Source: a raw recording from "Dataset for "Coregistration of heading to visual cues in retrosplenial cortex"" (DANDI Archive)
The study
The authors image calcium activity in posterior dysgranular retrosplenial cortex of awake, head-fixed mice inside a round, air-floated chamber with visual cues on its wall. They ask how this cortex aligns the sense of heading with visual landmarks. Local excitatory neurons or incoming axons are imaged in different recordings.

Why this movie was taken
It is one of many recordings, not chosen for what it shows. A motor turns the chamber (wall and floor) around female mouse SKKS090; this is the first rotation block, lit according to the protocol. Excitatory neurons express GCaMP6s (Slc17a7-Cre transgenic), which brightens when calcium rises with firing. There is one two-photon fluorescence panel, 1.63 µm per pixel (about 780 µm across). The clip has 150 frames, 0.4 s apart, from 0 to 59.6 s (assuming 10 raw frames/s; the file states about 20), each averaging 4 raw frames. Full turns back to the starting heading end at 18.6, 37.1 and 55.7 s; cue positions were not recorded. Sideways motion was corrected, but focus shifts remain; bleaching was not corrected. Contrast is fixed, and the picture may be rotated or mirrored.

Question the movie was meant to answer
Does the activity of individual neurons relate to the mouse's heading relative to the chamber, and if so, how?

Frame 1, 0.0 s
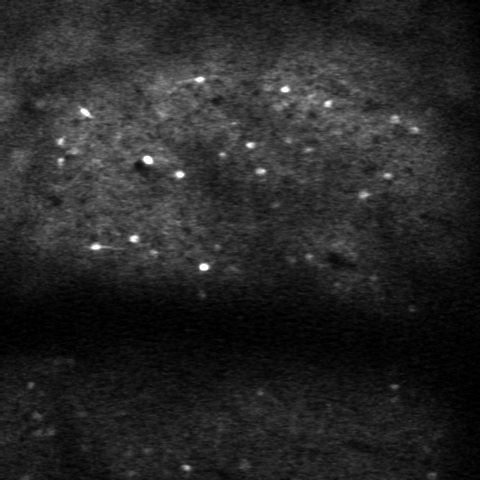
The excitatory neurons of posterior dysgranular retrosplenial cortex are at the start of the first rotation, with roughly twenty bright cell bodies scattered through dimmer neuropil, the mesh of dendrites and axons around them. Slc17a7 marks glutamatergic, mostly pyramidal cells. When they fire, calcium enters and GCaMP6s brightens within a few hundred milliseconds, then fades over a second or more, so each flash outlasts its spikes.

From other work, this cortex combines visual input with head-direction signals from the thalamus and hippocampal formation. Here the head is fixed while wall and floor turn, so vestibular organs should report no rotation; moving landmarks, and perhaps stepping, must supply the change in heading. A neuron tuned to heading should fire at the same phase of each turn, about every 18.6 s.

A few bright somata extend a thin process, probably a dendrite lying in the focal plane. Their brightness could mean recent firing or simply high resting fluorescence, which one frame cannot separate. Most other excitatory cells are probably too quiet to stand out. The broad dark band is probably a large surface vessel absorbing light, and the small hole beside one bright neuron perhaps a vessel in cross-section. Dimmer cells beyond the band may be less visible, not less active.

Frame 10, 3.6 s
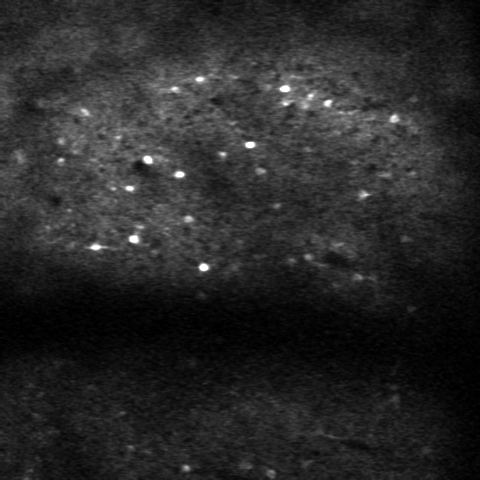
The active set of excitatory neurons is changing: some fall quiet while others start firing, as the chamber covers roughly a fifth of its first turn. From about 1.6 to 2.8 s, a small group between two already bright somata brightens. Two cells in the middle of the bright tissue follow by 3.2 s, and one beside the upper-edge neuron appears at 3.6 s. Meanwhile several initially bright cells fade over seconds, as expected when spiking stops and calcium is cleared. Others stay bright throughout, from sustained firing or high baseline fluorescence.

The staggered onsets, with steady cells between them, favour separate calcium rises over one abrupt focus shift, though slow axial drift could add to the changes, especially where processes appear or vanish. This turnover would fit neurons with different preferred headings, but stepping, arousal or the onset of rotation could also recruit them. Only recurrence near 22 s and 41 s would support heading tuning.

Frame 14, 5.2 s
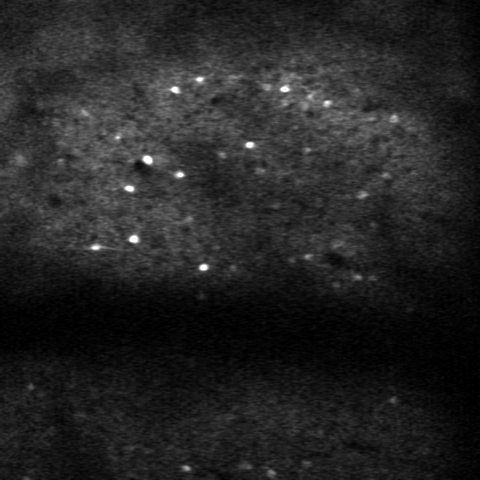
Two mid-tissue excitatory neurons that lit up together now part ways as the chamber passes just over a quarter turn. The paler one, nearer the large vessel, peaks at 2.8 s and roughly halves in brightness within 2 s, a pace that fits GCaMP6s decay after a short burst. The other, just beyond the hole, stays near its peak to 5.2 s, so its spiking probably continues. The small group between two bright somata dims as well. The soma beside the neuron at the upper edge, first seen at 3.6 s, reaches its peak by 4.0 s and is still bright at 5.2 s, most likely a new calcium rise.

A small focus shift probably contributes around 4.0 s: a thin process beyond the vessel vanishes just as a small spot appears elsewhere on that side. A short streak above the bright soma on the hole's side nearest the vessel also comes and goes within two frames, too fast for GCaMP6s decay.

Several of the brightest somata barely change, so they give no sign of heading tuning so far.

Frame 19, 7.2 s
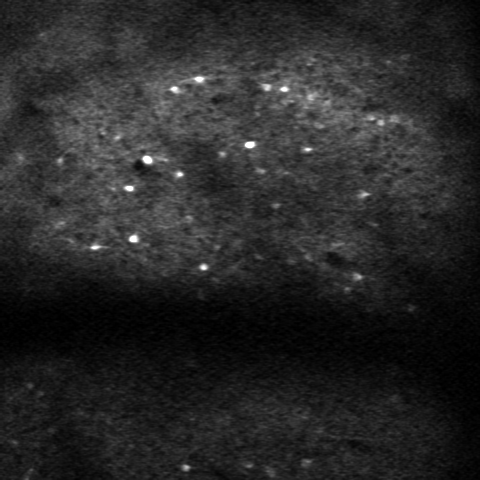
The imaged plane most likely shifts slightly in depth between 6.4 and 7.2 s, so the apparent changeover among excitatory neurons in this interval is weak evidence of firing. A thin process appears between the two neurons at the upper edge, another beside the soma next to the small hole, and the grain of the neuropil sharpens. At the same time, a soma at the far end of the bright group fades out and a faint cell beyond the vessel disappears. Calcium entry should not swap structures in and out across the whole tissue together.

Some cells may still be firing more. The central bright soma, a small cell beside it and the paler partner in the upper pair all brighten at 6.8 s and stay bright, while that partner's neighbour dims. Shared timing suits the shift, but a real rise could be hidden within it. If heading drives these cells, they should brighten again near 25.4 and 43.9 s.

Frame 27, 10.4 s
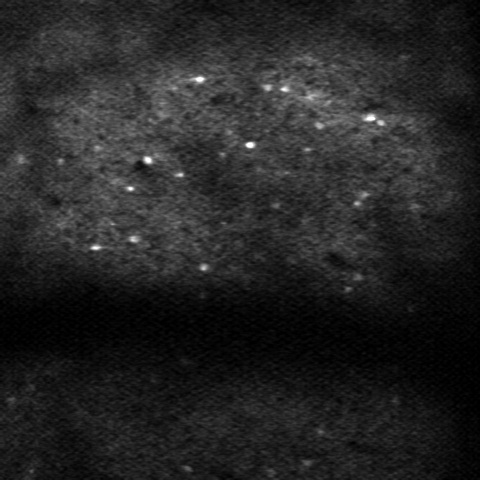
One excitatory neuron probably starts firing strongly as the chamber nears half a turn. A soma at the end of the bright tissue farthest from the neuron beside the small hole is dim at 7.6 s, bright by 8.0 s, and still bright at 10.4 s. Neighbouring structures show no matching jump and the grain of the neuropil around it holds, so calcium entry fits better than a focus shift. A heading-tuned cell should repeat this near 27 and 45.5 s.

Meanwhile, the soma that brightened at 3.6 s beside the upper-edge neuron fades steadily and is nearly gone by 10.4 s. The thin process of its neighbour remains visible until then, suggesting that spiking slowed and calcium was cleared rather than that the plane was lost.

At 10.4 s several somata dim together by about a tenth without a jump in neuropil grain. Such a shared dip could be a slight loss of focus or of collected light, so I do not read it as reduced firing. The central soma remains bright, without visible heading modulation so far.

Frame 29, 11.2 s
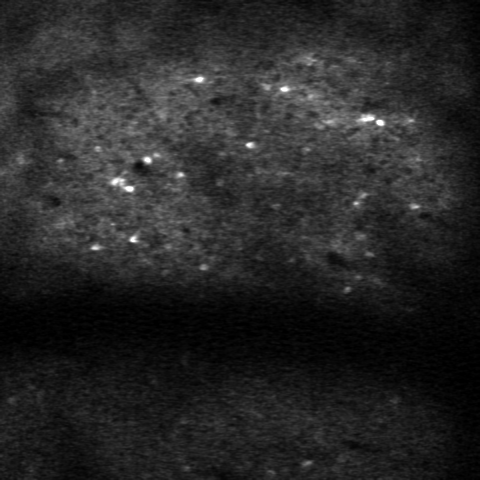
The sampled plane probably moves in depth again as the chamber reaches about three-fifths of its first turn, so little of this changeover can be credited to firing. By 11.2 s one soma near the large vessel has changed outline, and small dark gaps stand out more sharply in the neuropil. Some of these are probably quiet cell bodies, whose nuclei usually exclude GCaMP6s.

The strongest candidate for real activity is a small cluster touching the bright soma just beyond the hole. It is faint at 10.8 s and bright at 11.2 s, a rise fast enough for calcium entry during a burst, but its irregular, branched outline could also be neighbouring cells or a dendrite coming into focus. The somata at the far end of the bright tissue change too: a further soma emerges against the flank of the large one, which makes it look longer, and the small one beside them brightens. So many arrivals within two frames favour refocusing at least in part. Recurrence of the cluster near 29.8 and 48.3 s would support heading tuning.

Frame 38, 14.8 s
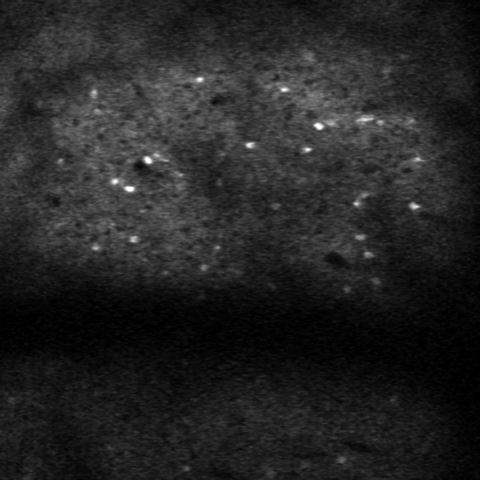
Several excitatory neurons brighten together as the chamber reaches about four-fifths of its first turn, so a change in the sampled depth explains much of this better than firing. Between 13.2 and 14.0 s the soma lying between the central soma and the far-end pair, the smaller cell below it and cells near both lateral edges all rise. The central soma is no steady reference: it has lost about 40% since 10.4 s and recovers in the same frames. The fine grain of the neuropil has also moved gradually away from its starting pattern, as slow axial drift would produce.

The soma between them had already been gaining by 12.0 s and is strongly bright at 14.4 s, so extra firing is possible but not separable from its entering the plane. If tuned to heading, it should recur near 33 and 51.5 s.

The far-end pair instead dims over several seconds, the smaller cell to less than half by 14.8 s. This fits calcium clearance after the firing suggested earlier, though drift could add to it. The branched cluster beyond the hole has shrunk to a compact soma, leaving its cause unresolved.

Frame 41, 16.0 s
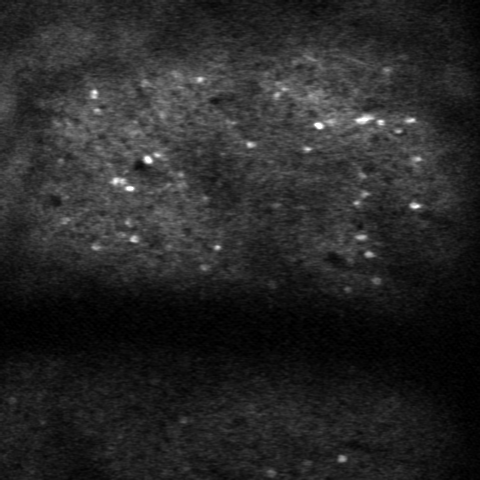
The plane most likely shifts in depth again as the chamber passes about 85% of its first turn, so the joint brightening of a row of neighbouring excitatory neurons says little about their firing. In the row running toward the edge farthest from the small hole, the outermost cell emerges by 15.2 s, the newer of the two touching somata strengthens by 15.6 s and the small cell between them peaks at 15.6 s and then dims. Their slight stagger would suit separate calcium rises, but cells with no link to the row rise in the same two frames: one near the upper edge, one near the large vessel, and faint ones by the lateral edge on the hole's side. A synchronous population burst could look like this too, yet it would not make structures replace each other.

That replacement is visible. Between 15.2 and 16.0 s, thin processes emerge near the upper edge of the tissue, a dark gap near the large vessel blurs, and beyond that vessel one spot replaces another. The faint cell beside the row, first visible at 15.6 s, probably entered the plane rather than fired.

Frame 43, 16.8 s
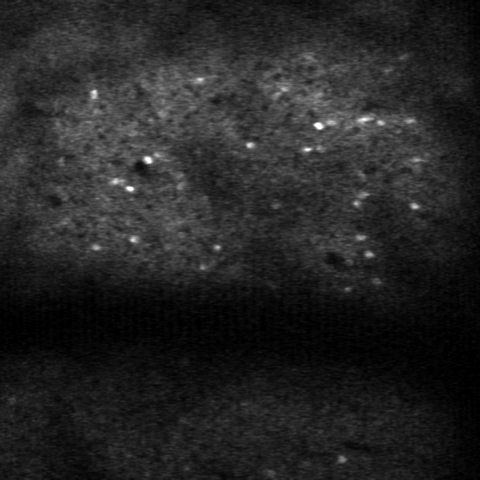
The imaged plane most likely shifts in depth again as the chamber reaches about 90% of its first turn, so the apparent quieting of excitatory neurons says little about their firing. By 16.4 s a small cell below the upper neuron on the hole's side of the tissue, another near the large vessel, a spot beyond that vessel and the thin process at the upper edge are all lost or nearly so. In the same step, dark gaps open in the neuropil at the far side. Such losses within 0.4 s are faster than GCaMP6s normally decays.

In the row, the newer of the two touching somata, the small cell and the outermost cell drop in the same step, and the faint cell beside them is nearly gone by 16.8 s. Rising and falling together with the rest of the tissue is what refocusing predicts.

A small cell beside one mid-tissue soma emerges at 16.4 s and persists, but its timing suits the shift too. The bright soma at the row's inner end barely changes.

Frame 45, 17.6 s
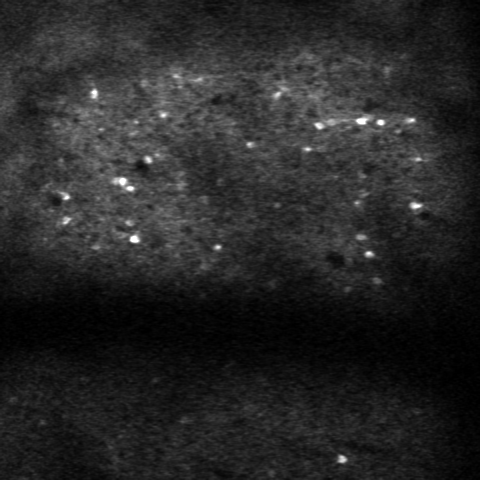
The imaged plane moves in depth again as the chamber nears the end of its first turn (about 95%), so the many apparent firing changes at 17.6 s remain ambiguous. The soma beside the small hole and the one at the row's inner end both dim, faster than GCaMP6s normally decays. Meanwhile a thin process appears along the row, and dark gaps sharpen on both sides of the tissue. The row's newer touching soma and its small neighbour brighten in the same step, further weakening their case as firing.

Cells on the hole's side rise too: two near the lateral edge, the paler member of the pair below the hole and a soma nearer the large vessel, all between 16.8 and 17.6 s. Their timing is shared with the row across the tissue and with a change in neuropil grain, so most of them have probably come into the plane. Calcium entry in some, or a brief shared burst, cannot be excluded. If tuned to heading they should brighten again near 36.2 and 54.7 s after dimming in between.

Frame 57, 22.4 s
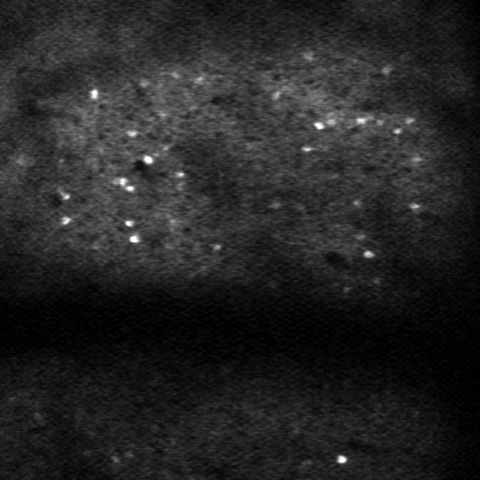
Several excitatory neurons probably raise their firing as the chamber completes its first turn and covers about a fifth of the second. A soma near the hole, on the side away from the vessel, appears by 18.4 s, holds through 21.6 s and dims by 22.4 s. Nearer the vessel, the smaller neighbour of a steady bright soma strengthens by 20.8 s and stays bright. If tuned to heading, they should recur near 37 and 39 s.

Depth shifts still intervene. At 20.8 s a beaded process, probably a dendrite, stands out beside the hole while its adjoining soma is dim. By 22.4 s this reverses, favouring refocusing. Changes in the outer row, where one cell fades and another emerges, remain ambiguous.

The two lateral-edge cells from 17.6 s persist, so they show no brief heading-locked response. The recurrence window for the 1.6 to 3.6 s candidates passes without a repeat: most stay near background, and the one just beyond the hole has been bright all along. This is a weak test, because the grain of the neuropil no longer matches the plane imaged then, and the silent cells may have drifted out of it.

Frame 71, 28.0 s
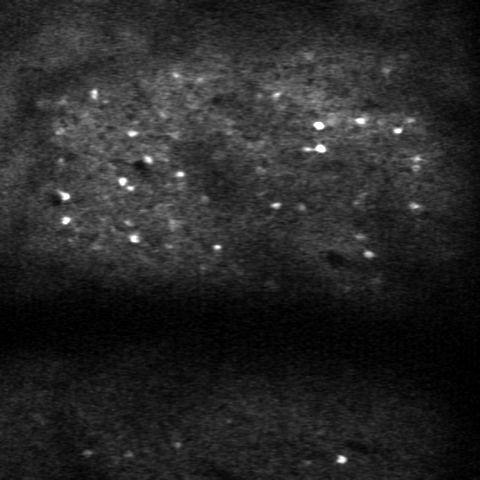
An excitatory neuron just below the row's inner end probably raises its firing strongly as the chamber goes from about a fifth to half of its second turn. The soma emerges beside a small bright process or cell at 23.2 s, strengthens by 24.4 s, and is among the brightest cells by 28.0 s. Its neighbours change far less and the neuropil around it keeps its grain, which favours calcium building up over repeated spikes. Its dip near 26.0 s coincides with dimming elsewhere, so a brief depth shift probably contributes there.

A mid-tissue soma nearer the vessel also climbs gradually, with a fainter neighbour joining by 27.2 s. Meanwhile the soma beside the small hole and one closer to the vessel dim over seconds, compatible with slower firing or focal drift.

An outer-row cell also brightens, but it lies nearly 50 µm from the neuron that rose at 8.0 s. That neuron stays faint near 27 s, so its predicted repeat does not come, although drift since the first turn weakens this test. If heading drives the strong neuron, it should brighten again by about 46.5 s.

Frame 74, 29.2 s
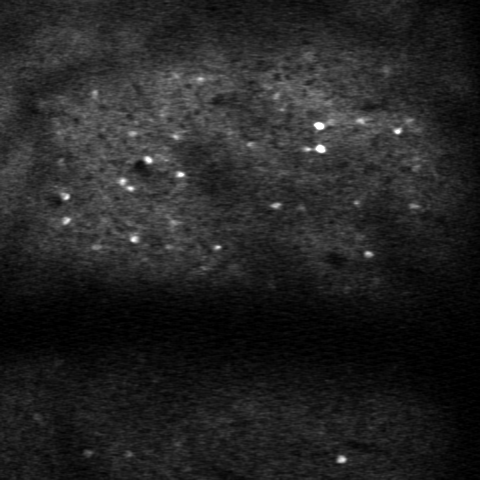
The imaged plane most likely shifts in depth as the chamber reaches about 57% of its second turn, so this changeover says little about firing. By 28.4 s a soma at the upper edge, another above the hole and a thin process beside the hole's soma come into view. At 28.8 s several cells dim in one step: two on the hole's side, the larger of the pair below the hole and some in the outer row. The hole's soma brightens in that step, and dark gaps in the neuropil sharpen by 29.2 s.

The strong neuron below the row's inner end stays bright, so its calcium signal probably remains high.

A shift also came at 10.8 to 11.2 s, about a second later in the first turn. Brain motion could follow the rotation, perhaps through the mouse bracing or stepping, but one loose match may be chance. Either way, recurrence alone, including the branched cluster's near 29.8 s, would not establish heading tuning; steady neighbours would also be needed.

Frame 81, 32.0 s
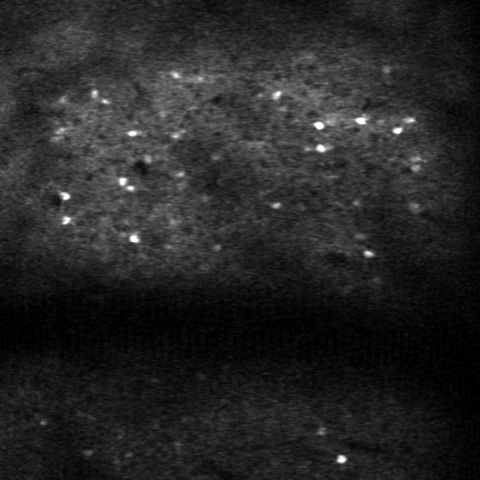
Several excitatory neurons that dimmed abruptly at 28.8 s regain their brightness as the chamber goes from about 57% to 72% of its second turn, so their recovery probably reflects the plane returning at least as much as new firing. The larger of the pair below the hole and a mid-row cell climb back by 30.4 s. The soma above the hole, on the side away from the vessel, follows by 30.8 s and holds to 32.0 s. It had already been bright from 18.4 s until the shift, so this is no fresh onset, and its brightness spans most of the turn rather than marking one heading.

The hole's soma, a mid-tissue cell beside it and one closer to the vessel instead fade over 2 to 3 s. This fits calcium clearance after spiking slows, though slow focal drift could dim them together. No branched cluster visibly reappears near 29.8 s, so its heading tuning gains no support.

At 32.0 s a further small depth shift probably contributes, because new cells appear near the lateral edge and beyond the vessel, along with thin processes.

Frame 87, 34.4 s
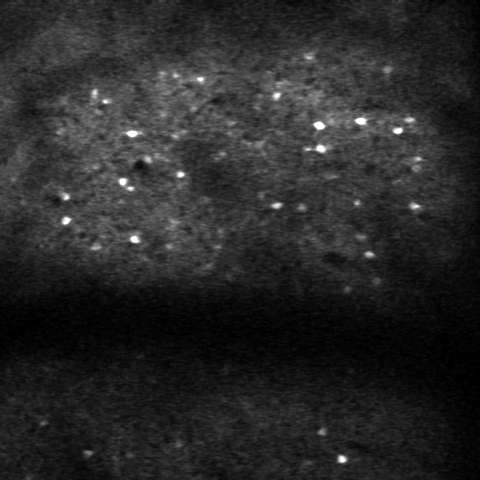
One excitatory neuron on the mid-tissue side of the small hole probably raises its firing as the chamber goes from about 72% to 85% of its second turn. Its soma stays dim through 33.2 s, then climbs from 33.6 s to be bright at 34.4 s. The pair below the hole shows no matching rise, so calcium entry fits better than refocusing. An upper-edge neuron also brightens by 34.0 s, in a single step. If tuned to heading, both rises should recur near 52.3 s; I noted neither one turn earlier, near 15.3 s.

The neuron above the hole is still bright, compatible with continued firing. The row cannot show a repeat near 33.7 s because its main cells are already bright. Its inner-end soma likewise stays steadily bright through 33 s and most of this turn, so neither marks a preferred heading.

Other gains, including a lateral-edge soma and two neighbouring mid-tissue cells nearer the vessel, are ambiguous: fainter cells appear around the same time, so the imaged depth probably shifts too.

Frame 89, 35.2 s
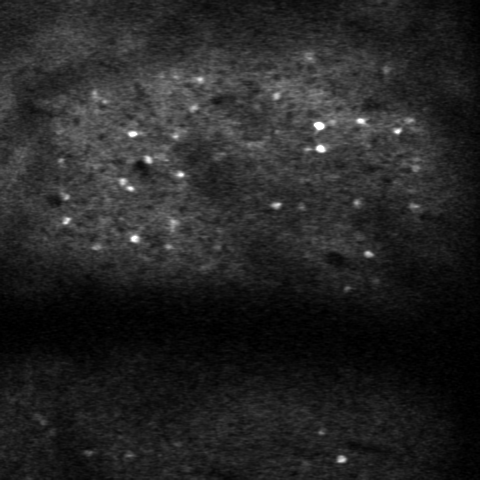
The imaged plane most likely shifts in depth as the chamber reaches about 90% of its second turn, so this apparent quieting of excitatory neurons is weak evidence of reduced firing. From 34.8 to 35.2 s, cells across the tissue dim together: the upper pair on the hole's side, the larger member of the pair below the hole, several outer-row neurons and a lateral-edge soma. Meanwhile the hole's soma brightens, a cell emerges between it and the upper edge, and dark gaps in the neuropil sharpen.

The upper-edge neuron credited with a rise at 34.0 s dims too, so that rise may have been partly refocusing. The neuron above the hole and the one on its mid-tissue side stay fairly bright, compatible with lingering calcium.

A similar dimming came at 16.4 s, at nearly the same phase of the first turn. Rotation-linked brain movement, perhaps from stepping or bracing, could cause this and mimic heading tuning. However, the tissue-wide rises and falls of the two turns do not otherwise line up, so the match may be chance.

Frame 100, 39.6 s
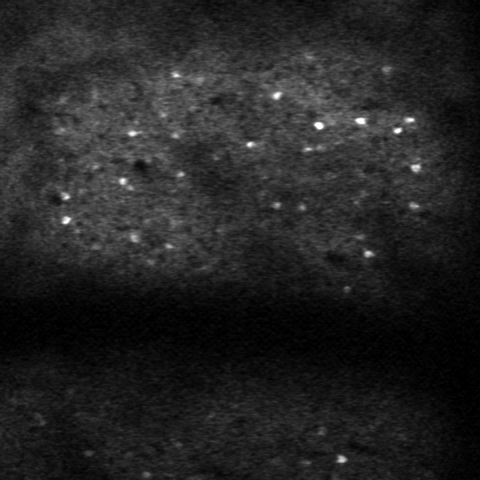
The strong excitatory neuron below the row's inner end probably reduces its firing as the chamber completes its second turn. Its soma drops from among the brightest at 35.6 s to dim by 36.8 s and faint by 39.6 s. The bright soma just above barely changes and the small cell or process alongside persists, so calcium clearance fits better than lost focus. This neuron stayed bright for about 12 s, so any heading preference would be broad; tuning would require renewed brightening from about 41.8 s.

Two other neurons, about 270 µm apart, probably start firing within the same half second early in the third turn. Both are faint at 37.2 s, half risen at 37.6 s and bright from 38.0 to 39.6 s, while most lit cells change little and the neuropil grain holds. One lies near the lateral edge below the row's outer end; the other is the central soma that was bright early in the first turn. If tuned to heading, they should repeat near 56.3 s, but neither rose near 19 s. The soma that strengthened by 20.8 s stays near background at 39 s, and the one that appeared at 18.4 s has been bright since before 37 s, so neither supports tuning.

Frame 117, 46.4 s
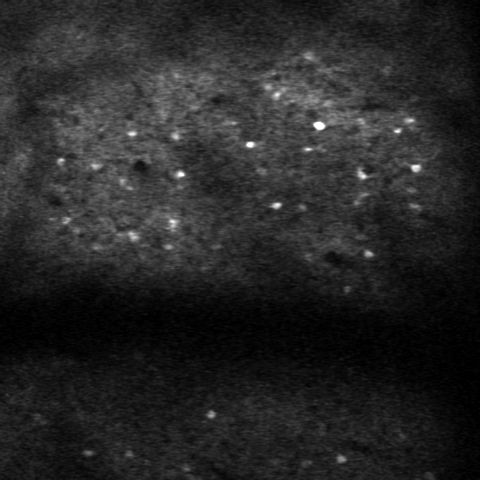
The strong excitatory neuron below the row's inner end probably does not repeat its firing as the chamber goes from about 13% to half of its third turn, if speed is steady. One turn earlier it rose at 23.2 s and stayed bright beyond 28.0 s, so heading tuning predicted renewed brightness from about 41.8 s. It remains faint to 46.4 s, although the small cell beside it is still visible, so lost focus alone is an unlikely explanation. This argues against simple heading tuning, though one missed turn cannot exclude variable responses.

A neuron beyond the large vessel probably raises its firing: faint at 42.0 s, it is bright by 44.0 s while the brightest soma there stays fairly steady. The row cell next to the inner end fades over seconds, compatible with calcium clearance.

Depth shifts still confound the rest. Several mid-tissue somata dim around 44.0 to 45.2 s, then brighten together by 46.4 s, when a soma with a nearby thin process also appears below the row.

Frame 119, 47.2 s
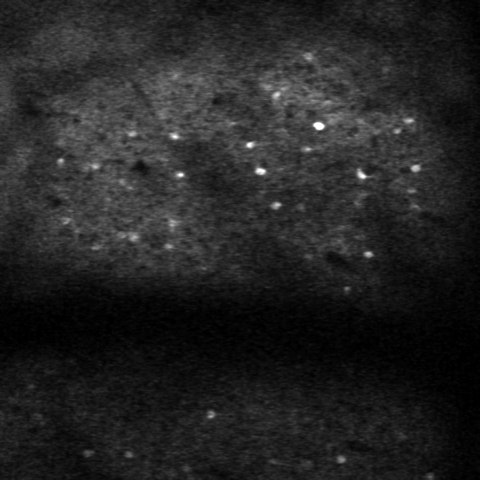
A mid-tissue excitatory neuron probably begins a burst of firing as the chamber passes half of its third turn. Its soma, lying between two already bright cells, is a pale disc at 46.4 s, clearly brighter at 46.8 s and among the brightest by 47.2 s. Because the soma was already faintly in view and the cells above and below it hold steady or dim slightly, calcium entering faster than it is cleared fits better than refocusing, though the neuropil nearby also changes somewhat. The same soma was bright during the first seconds of the first turn, then stayed low near 9.7 and 28.2 s, the matching points of the first two turns. It therefore fires at different headings on different turns, which argues against simple heading tuning.

Several somata on the hole's side, in the outer row and near the lateral edge that had brightened together at 46.0 to 46.4 s ease off again by 47.2 s. Their shared rise and decline fits a brief change in focus better than separate bursts, so I do not count them as new firing.

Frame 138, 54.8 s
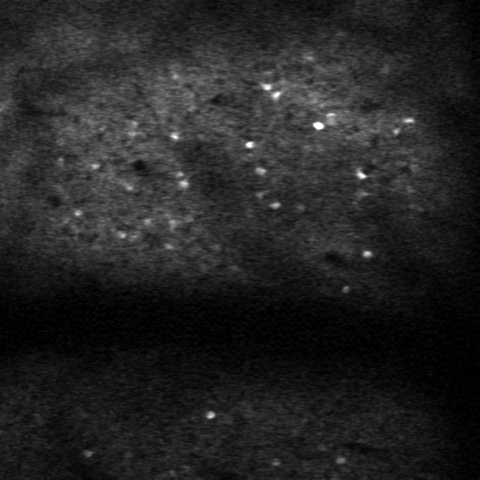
One excitatory neuron at the upper edge probably raises its firing as the chamber goes from about 54% to 95% of its third turn. Its soma is faint through 49.6 s, bright by 50.4 s and still bright at 54.8 s. Its adjoining neighbour remains visible and the neuropil around it keeps its grain, so calcium entry fits better than lost or regained focus. It lies about 110 µm from the upper-edge neuron that rose by 34.0 s, so it is not a repeat of that rise, and that neuron shows none near 52.3 s. The soma brightening now also rose near 7 s, about 40% into the first turn, but not in the second; here it rises at about 72%. Its firing does not follow one heading.

A soma nearer the lateral edge, beyond the hole, fades over several seconds, as calcium clearance would allow. The mid-tissue neuron that burst at 46.8 s declines from about 53 s. By 54.8 s one cell beside the hole is dim while another emerges against it, perhaps a small change of depth.

A depth shift probably intervenes by 52.4 s, when several small somata and a curved process appear together and one spot replaces another beyond the vessel.

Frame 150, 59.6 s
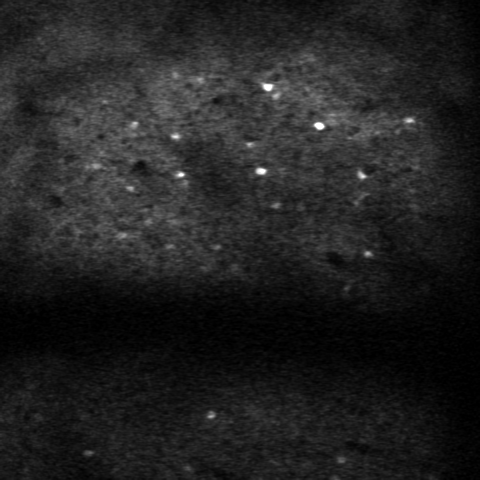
A mid-tissue excitatory neuron probably starts a second burst as the recording enters a fourth turn. It is the soma that burst at 46.8 s. It declines to a pale disc by 57.6 s, is bright by 58.8 s and brighter still at 59.6 s, while its nearest bright neighbours hold or dim, favouring calcium entry. The two bursts are about 12 s apart, not one turn, and start at headings more than 200 degrees apart. One upper-edge neuron brightens alongside, but its adjoining neighbour dims and a dark gap near the vessel sharpens, so a depth shift may contribute to that change.

The soma midway between these two neurons fades by about half from 54.8 to 56.4 s and recovers only in part, fitting calcium clearance. A cell nearer the vessel, bright from 55.6 to 58.0 s, halves in one step at 58.4 s as many cells dim together, so lost focus probably explains it.

The two neurons that switched on together at 37.6 s do not do so again near 56.3 s. Across three turns, individual neurons change activity, but none repeats convincingly at one heading. Focus changes and few turns leave weak or broad tuning possible.

